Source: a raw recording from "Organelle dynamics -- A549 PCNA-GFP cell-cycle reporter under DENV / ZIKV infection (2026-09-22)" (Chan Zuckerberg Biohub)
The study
Live A549 human lung adenocarcinoma cells, endogenously tagged with PCNA-GFP, were filmed uninfected or after Dengue or Zika virus at MOI 5 (28 fields per condition, one well each), on a combined label-free and light-sheet microscope. The collection follows a cell-cycle reporter under infection; 70,000 cells were seeded per well.

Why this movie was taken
It is one field of the uninfected control well, C2, for comparison with the infected wells. It was not chosen for what it shows and may be uneventful. Left panel: PCNA fluorescence (white), a reporter of DNA replication foci in S phase. Right panel: label-free phase of the same field, one plane. There are 91 frames, 30 min apart, from 3 h to 48 h after the other wells were infected; 0.227 µm per pixel. Fluorescence is a projection that may not span the cells' whole depth, reduced in size and shown at gamma 0.55 with fixed contrast; the brightest parts can saturate. Bleaching, drift and focus are uncorrected. Fields of one well can overlap, so they are not independent replicates. Machine-predicted nucleus and membrane channels are not shown.

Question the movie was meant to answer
How do the PCNA signal and the appearance of uninfected cells behave over this period?

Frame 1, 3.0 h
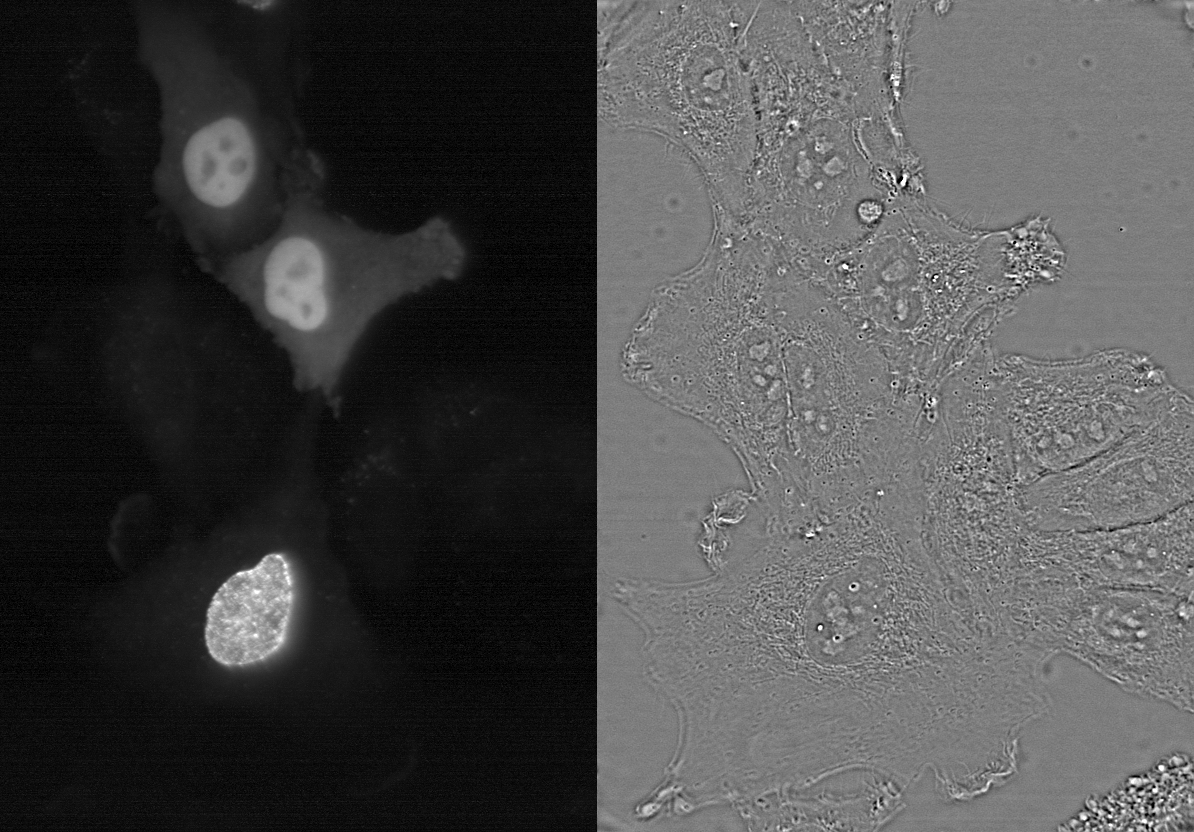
These A549 lung adenocarcinoma cells carry GFP on PCNA, the ring-shaped clamp that encircles DNA and tethers polymerases at replication forks. In G1 and G2 most PCNA is unloaded and spreads evenly through the nucleoplasm. In S phase it gathers into foci whose pattern shifts as euchromatin, then heterochromatin, is copied, and in mitosis, when the envelope opens, it disperses through the cell. With no virus here, the movie tests how this cycle runs by itself, as the baseline for the infected wells.

The cells are now attached, spread and in contact, with ruffled free edges and clear nucleoli, and none in view is evidently in mitosis. The large lower cell is in S phase: PCNA is concentrated in its nucleus as many foci, with a continuous-looking accumulation along the nuclear border. Replication at peripheral heterochromatin suggests mid S phase, though one frame cannot fix the stage. Two upper cells hold smooth nuclear PCNA excluded from the nucleoli, plus a fainter cytoplasmic pool, so they are in G1 or G2; a later division or onset of foci would show which. Most neighbours have intact nuclei in phase but almost no GFP, probably because they lack or barely express the tagged allele, although low PCNA in non-cycling cells is also possible.

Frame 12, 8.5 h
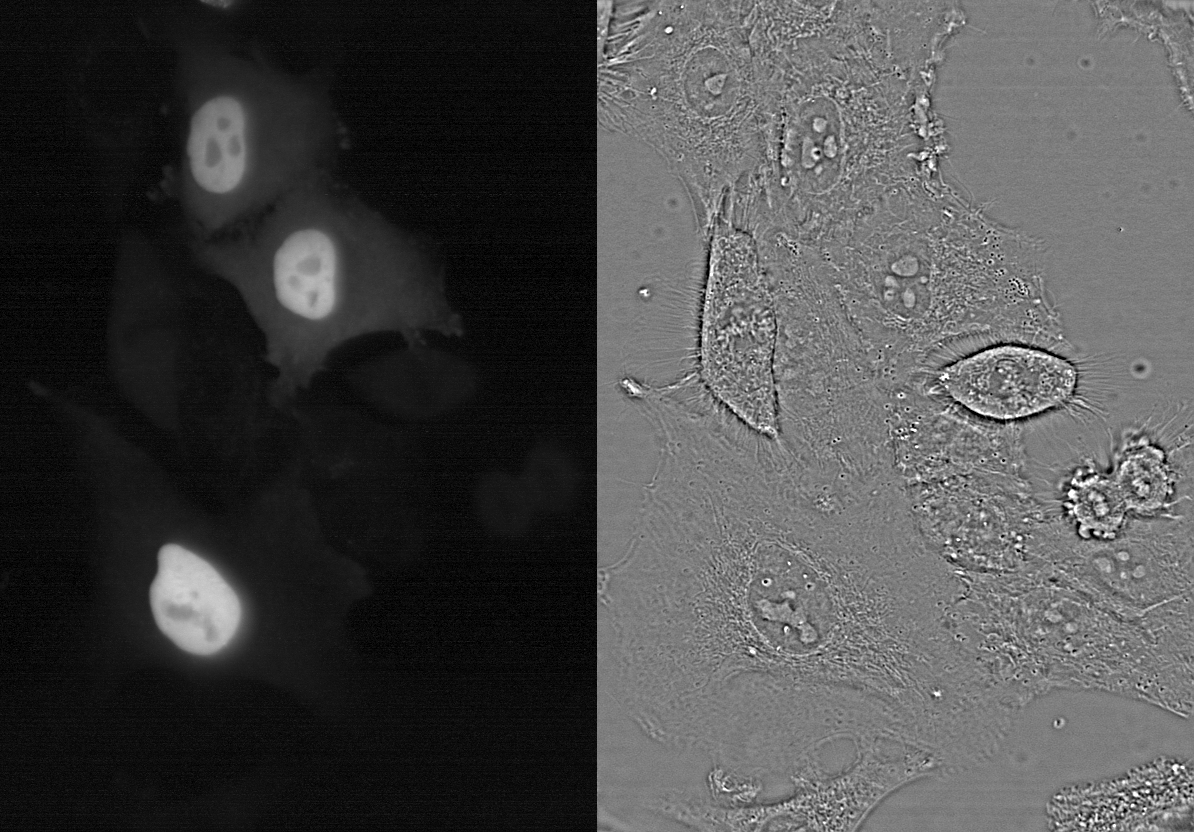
The large lower cell finishes replicating its DNA and enters G2. Its fine, partly peripheral PCNA foci give way by 5–6 h to fewer, larger, brighter ones, the pattern known elsewhere for late-replicating heterochromatin. Scattered foci remain at 6.5 h, most are gone by 7.0 h, and a few points persist to 8.0 h; by 8.5 h PCNA is smooth outside the nucleoli. The clamps were therefore unloaded as the last forks finished, releasing PCNA into the nucleoplasm rather than destroying it. Completion within about four hours places the 3 h pattern in mid to late S.

The two upper cells form no foci, so they remain in G1 or G2.

Dim neighbours are cycling too. One rounds fully at 3.5 h and is two blebbing daughters by 4.0 h, which then respread. By 8.5 h two more have contracted into thick bodies tethered by retraction fibres, probably rounding for mitosis, and another blebbing pair looks newly separated. Low PCNA from quiescence is thus unlikely for these cells; poor tagging fits better. Their faint whole-cell glow may be autofluorescence from thicker bodies.

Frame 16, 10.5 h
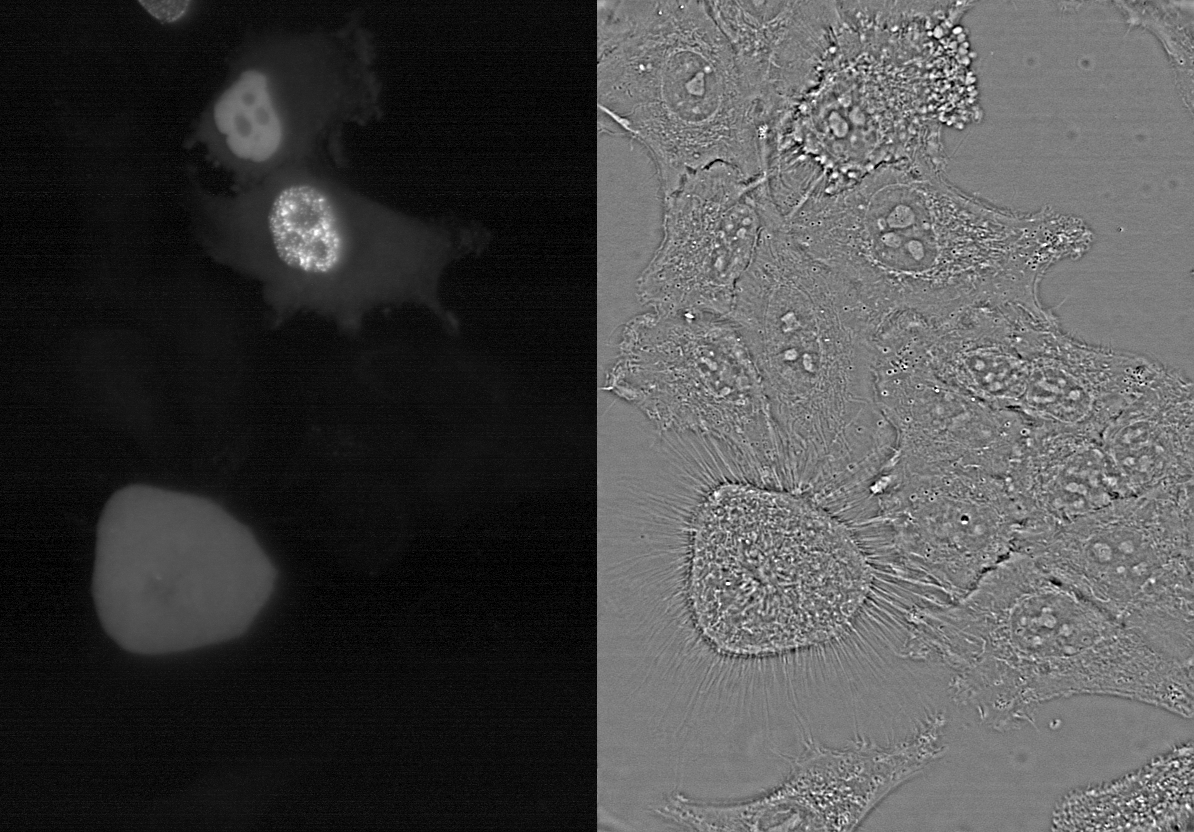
The large lower cell enters mitosis between 10.0 and 10.5 h, 3–4 h after most of its foci vanished and roughly 1.5–2.5 h after the last points did. That focus-free G2 resembles the 129 ± 15 min measured from last focus to envelope breakdown in HeLa cells (PMC3447815). Its envelope opens and PCNA floods the whole cell, so the nuclear signal falls by dilution, apart from a slightly darker central patch where chromosomes probably exclude it. The cell simultaneously rounds into a thick body, leaving retraction fibres that keep it anchored. No division is visible yet.

The middle tagged cell starts S phase: faint specks at 10.0 h become dense, bright foci by 10.5 h while the nucleoplasm between them dims. Clamps are therefore being loaded from the existing free pool as many origins fire. This settles its earlier stage as G1.

The uppermost tagged cell keeps smooth PCNA in an intact, now indented nucleus. Its blebbing, thickened edge suggests cortical contraction rather than mitosis; early injury is possible.

Both contracted dim neighbours divided by 9.0 h and their daughters had largely respread by 9.5 h, confirming that dim cells cycle.

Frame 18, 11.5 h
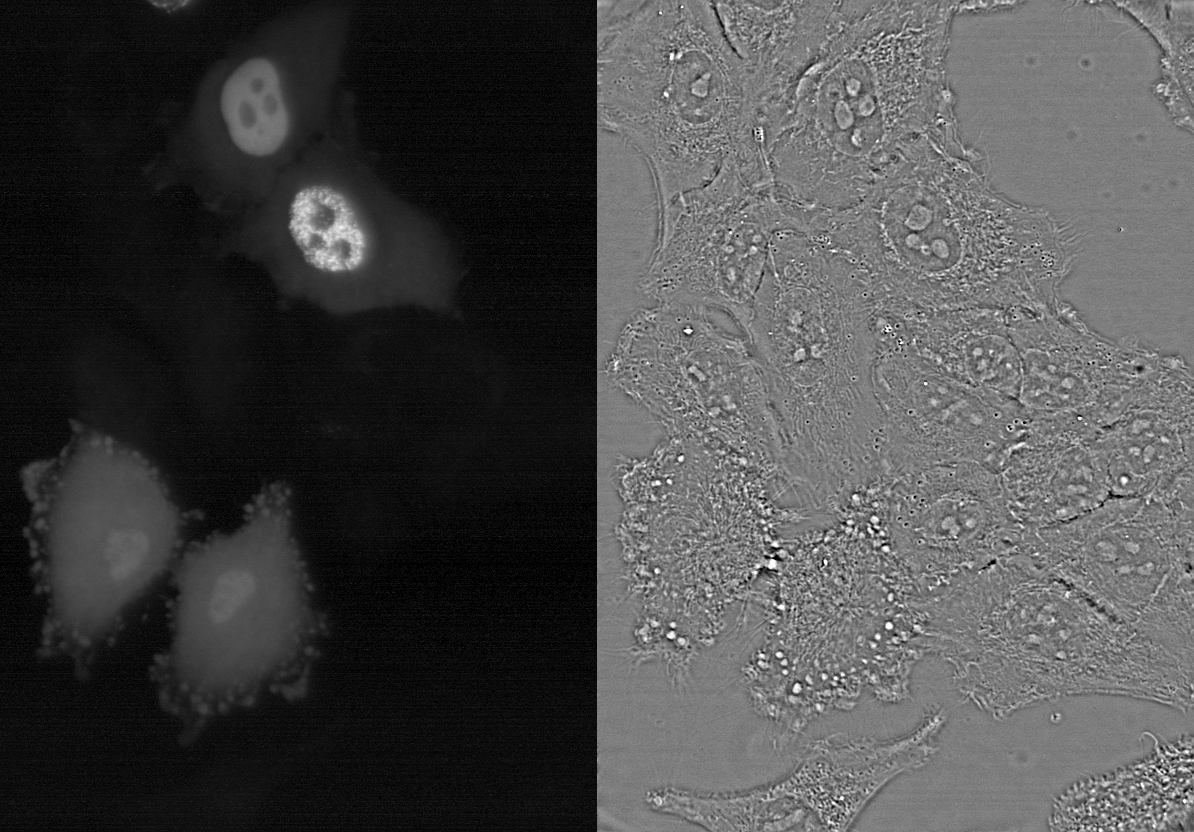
The large lower cell completes mitosis. At 11.0 h it is fully round, and a narrow PCNA-poor bar crosses it: the metaphase plate edge-on, where compact chromosomes exclude the clamp. By 11.5 h two daughters lie on either side of that plane, so anaphase and cleavage took under 30 min, and envelope opening to anaphase about 0.5–1.5 h. Each daughter has a small nucleus only slightly richer in PCNA than its cytoplasm, so the envelopes have probably resealed and import has begun recovering the dispersed pool. The daughters are already flattening, with blebbing margins where the cortex is probably still contractile.

The middle cell advances through early S: its foci become denser and fill the nucleoplasm around the nucleoli, consistent with many active replication sites in euchromatin.

The uppermost cell lost its blebs and respread by 11.0 h, and its nucleus is smooth again. That reversibility argues against the injury I raised earlier and favours transient cortical contraction.

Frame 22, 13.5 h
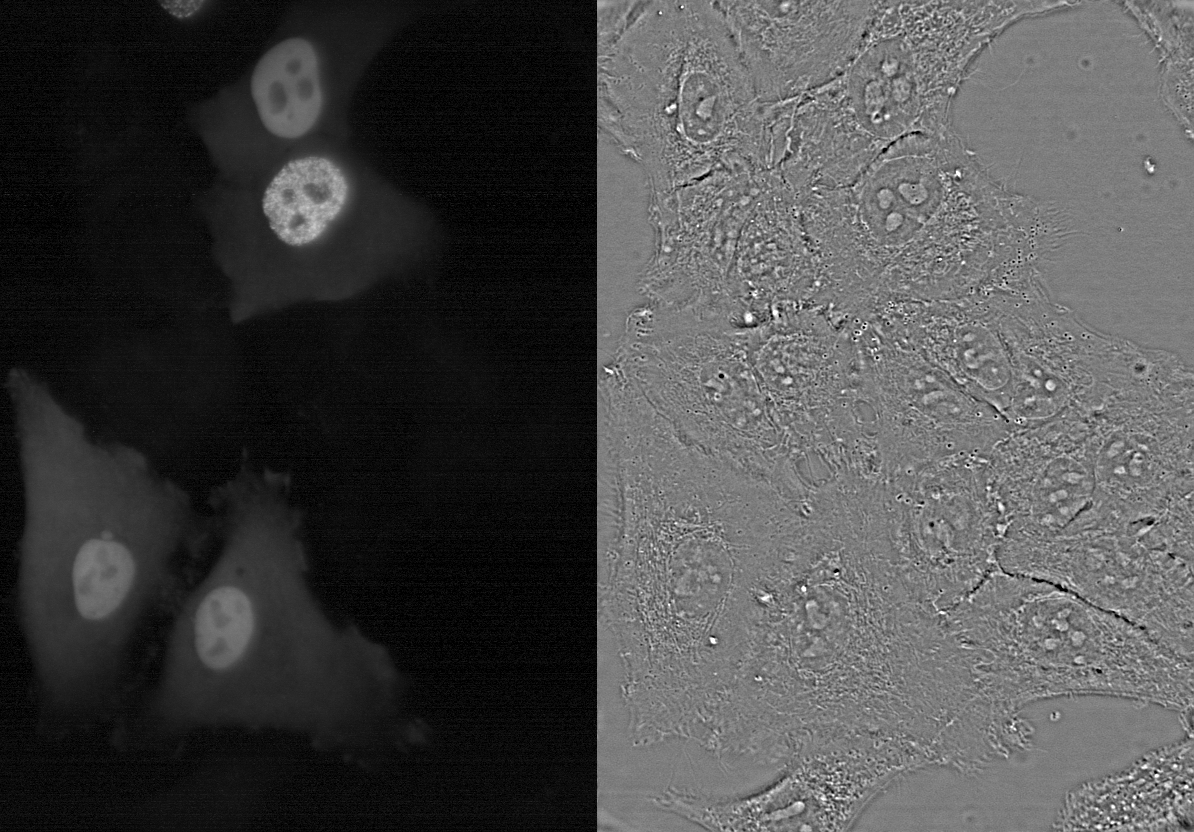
The two lower daughters rebuild their interphase nuclei and enter G1. Their blebs shrink by 12.0 h and are gone or nearly so by 12.5 h as the cells flatten. Their nuclei enlarge and gain PCNA contrast, while nucleoli reappear as PCNA-poor areas. Nuclear import is probably recovering the dispersed clamp, though thinning of the spreading cytoplasm also lowers its signal. Neither daughter has replication foci, and PCNA remains clear in the cytoplasm two hours after cleavage.

The middle cell is about 3 h into S phase. Its nucleus becomes larger and rounder, and its dense foci become finer and more even without accumulating at the nuclear border. It is still in the early pattern, copying mostly euchromatin.

Below it, a dim neighbour contracts by 12.5 h, appears as two thick bodies at 13.0 h and respreads by 13.5 h. The local nuclear count rises from three to four, so it probably divided.

The uppermost cell still has smooth PCNA; its G1 or G2 status remains open.

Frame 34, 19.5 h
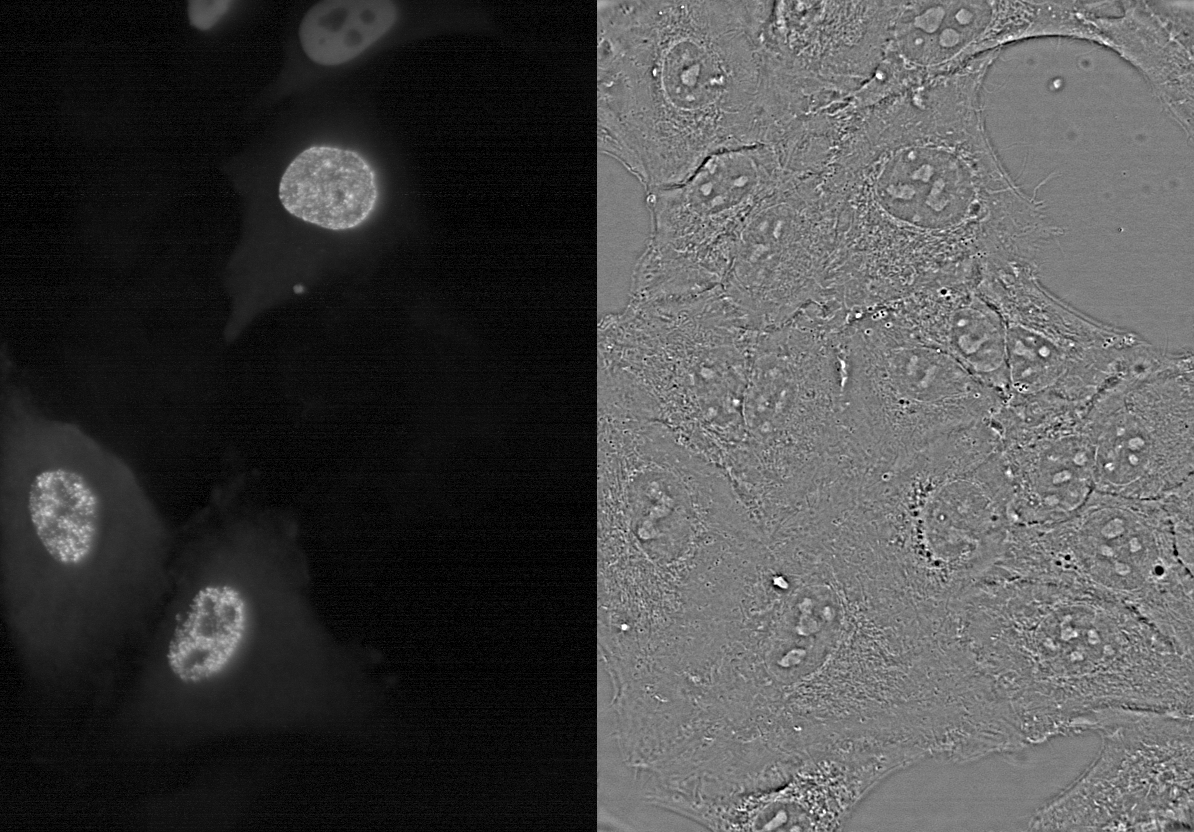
Both lower daughters cross from G1 into S phase, giving an unperturbed G1 length. The daughter nearer the cell-sheet centre is smooth at 17.5 h, grainy at 18.0 h and full of foci by 18.5 h; its sister is smooth at 18.5 h and has foci by 19.0 h. G1 therefore lasted roughly 6–7 h and 7–8 h after cleavage. Cytoplasmic PCNA falls as foci form, perhaps through further nuclear import and retention on DNA. While still in G1, each daughter carries a small PCNA-positive body beside its nucleus, possibly a micronucleus or nuclear bud from the preceding mitosis.

The middle cell, now about 9 h into S, shifts from early toward mid S. Its nucleus has enlarged, and foci now line the nuclear border and cover the formerly PCNA-poor nucleolar areas. Phase still shows nucleoli, so replication of perinucleolar heterochromatin probably masks them in projection.

A tagged cell at the upper field edge loses most foci by 16.5 h and the rest by 17.0 h, probably entering G2.

The uppermost cell has shown no foci for 16.5 h. Compared with the lower cell's focus-free G2 of 1.5–2.5 h, this favours prolonged G1 or quiescence, although G2 arrest remains possible.

From about 15.5 h, small dark bodies cluster beside the nucleus of a dim cell.

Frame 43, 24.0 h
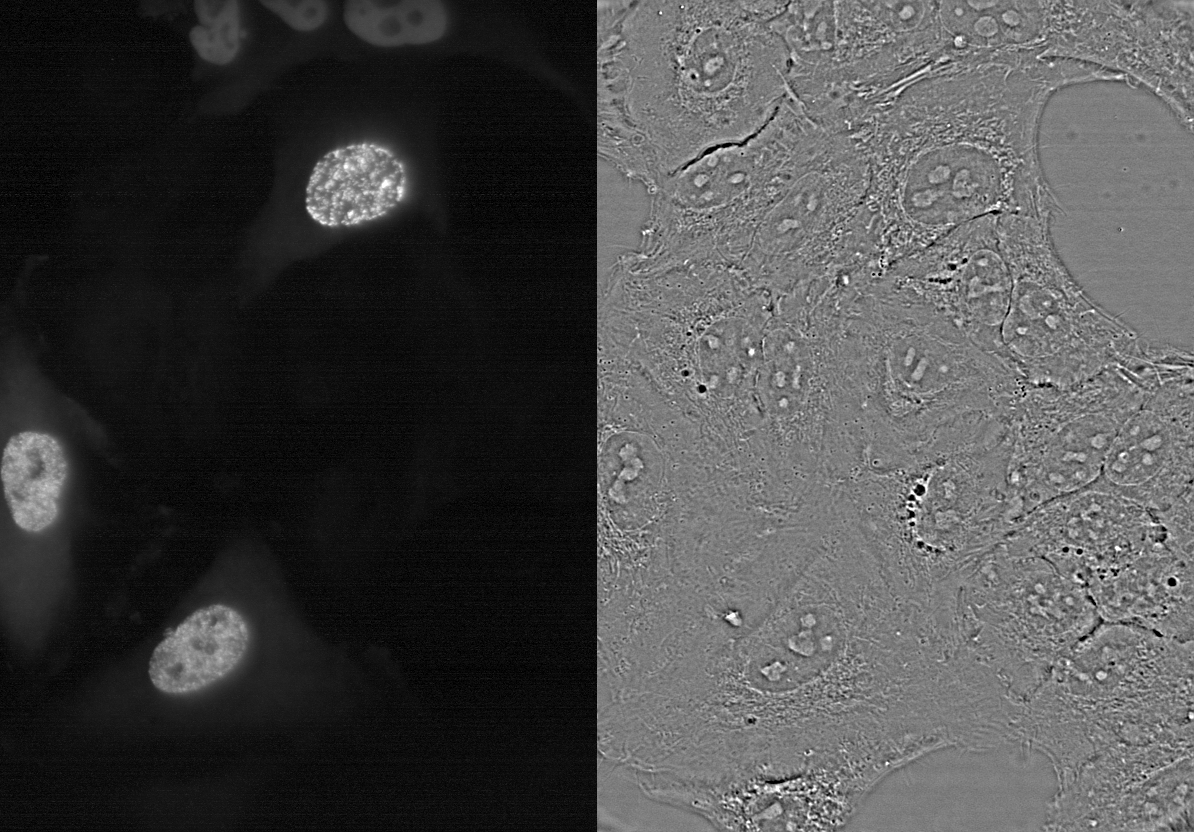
The middle cell moves from mid toward late S phase. Around 20 h its PCNA is still fine and evenly spread, with a lined nuclear border. From 22.0 h larger, brighter foci appear, and by 24.0 h many coarse foci stand out inside the nucleus and along its rim. Clamps are therefore probably concentrating on late-replicating heterochromatin about 14 h into S phase, with replication still unfinished.

Both lower daughters remain in early S: their enlarging nuclei fill with finer, more even PCNA as the coarse initial foci blur together, repeating the middle cell's earlier sequence.

The tagged cell at the upper edge confirms its G2 reading by dividing. Its nucleus is smooth at 20.0 h, PCNA fills a blebbing body at 21.0 h, and two nuclei are present by 21.5 h, one of them lobed from 22.0 h. Its focus-free G2 lasted roughly 3–4.5 h. The lobed shape may reflect incomplete reshaping or uneven chromosome segregation.

A dim neighbour rounds at 21.0 h and leaves two daughters by 21.5 h. Another, which already carries dark cytoplasmic bodies, is in anaphase at 23.0 h, with two separated chromosome plates, so those bodies do not block its division. The uppermost cell still lacks foci.

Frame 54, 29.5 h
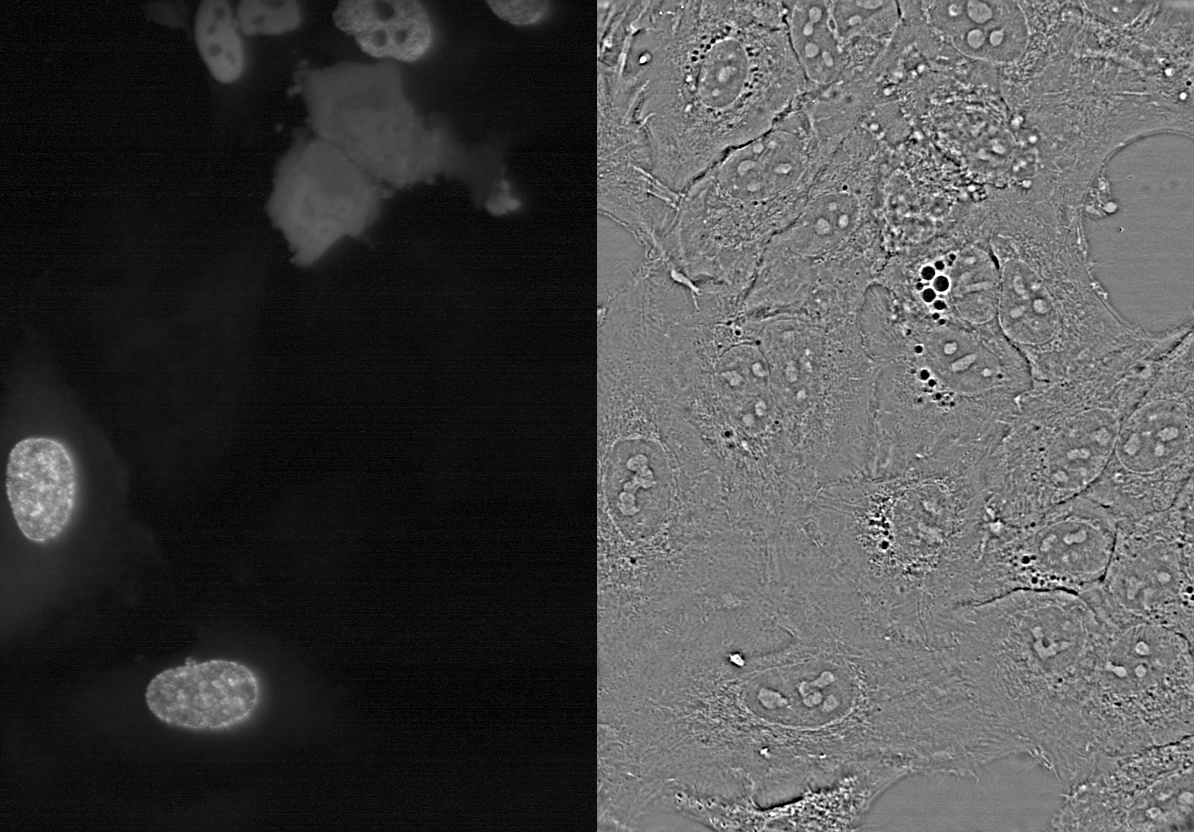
The middle cell finishes its cycle. Its PCNA foci become larger, brighter and better separated by 25.0 h, then disappear by 26.0 h as smooth PCNA fills the nucleoplasm around reappearing nucleolar gaps. S phase therefore lasted about 15–16 h, roughly twice the 7.2 h measured by PCNA imaging in HeLa cells (PMC3447815). The nucleus is still intact at 27.5 h; at 28.0 h PCNA fills a contracted cell, and by 28.5 h there are two blebbing daughters, so G2 took roughly 1.5–2.5 h and mitosis through cleavage about an hour or less. By 29.5 h the daughters respread with faint nuclei.

The uppermost cell finally forms foci by 25.5–26.0 h and keeps them, which settles it as a very long G1 (over 22 h) and argues against G2 arrest. The lobed daughter nucleus beside it is now a smooth oval, favouring incomplete reshaping.

Both lower daughters reach mid S, with foci lining the nuclear border and nucleolar gaps obscured.

In several dim cells, dark perinuclear bodies enlarge and multiply. Nucleoli look bright here, so these may be fluid-filled vacuoles, though phase alone cannot exclude lipid droplets, and they arise without virus.

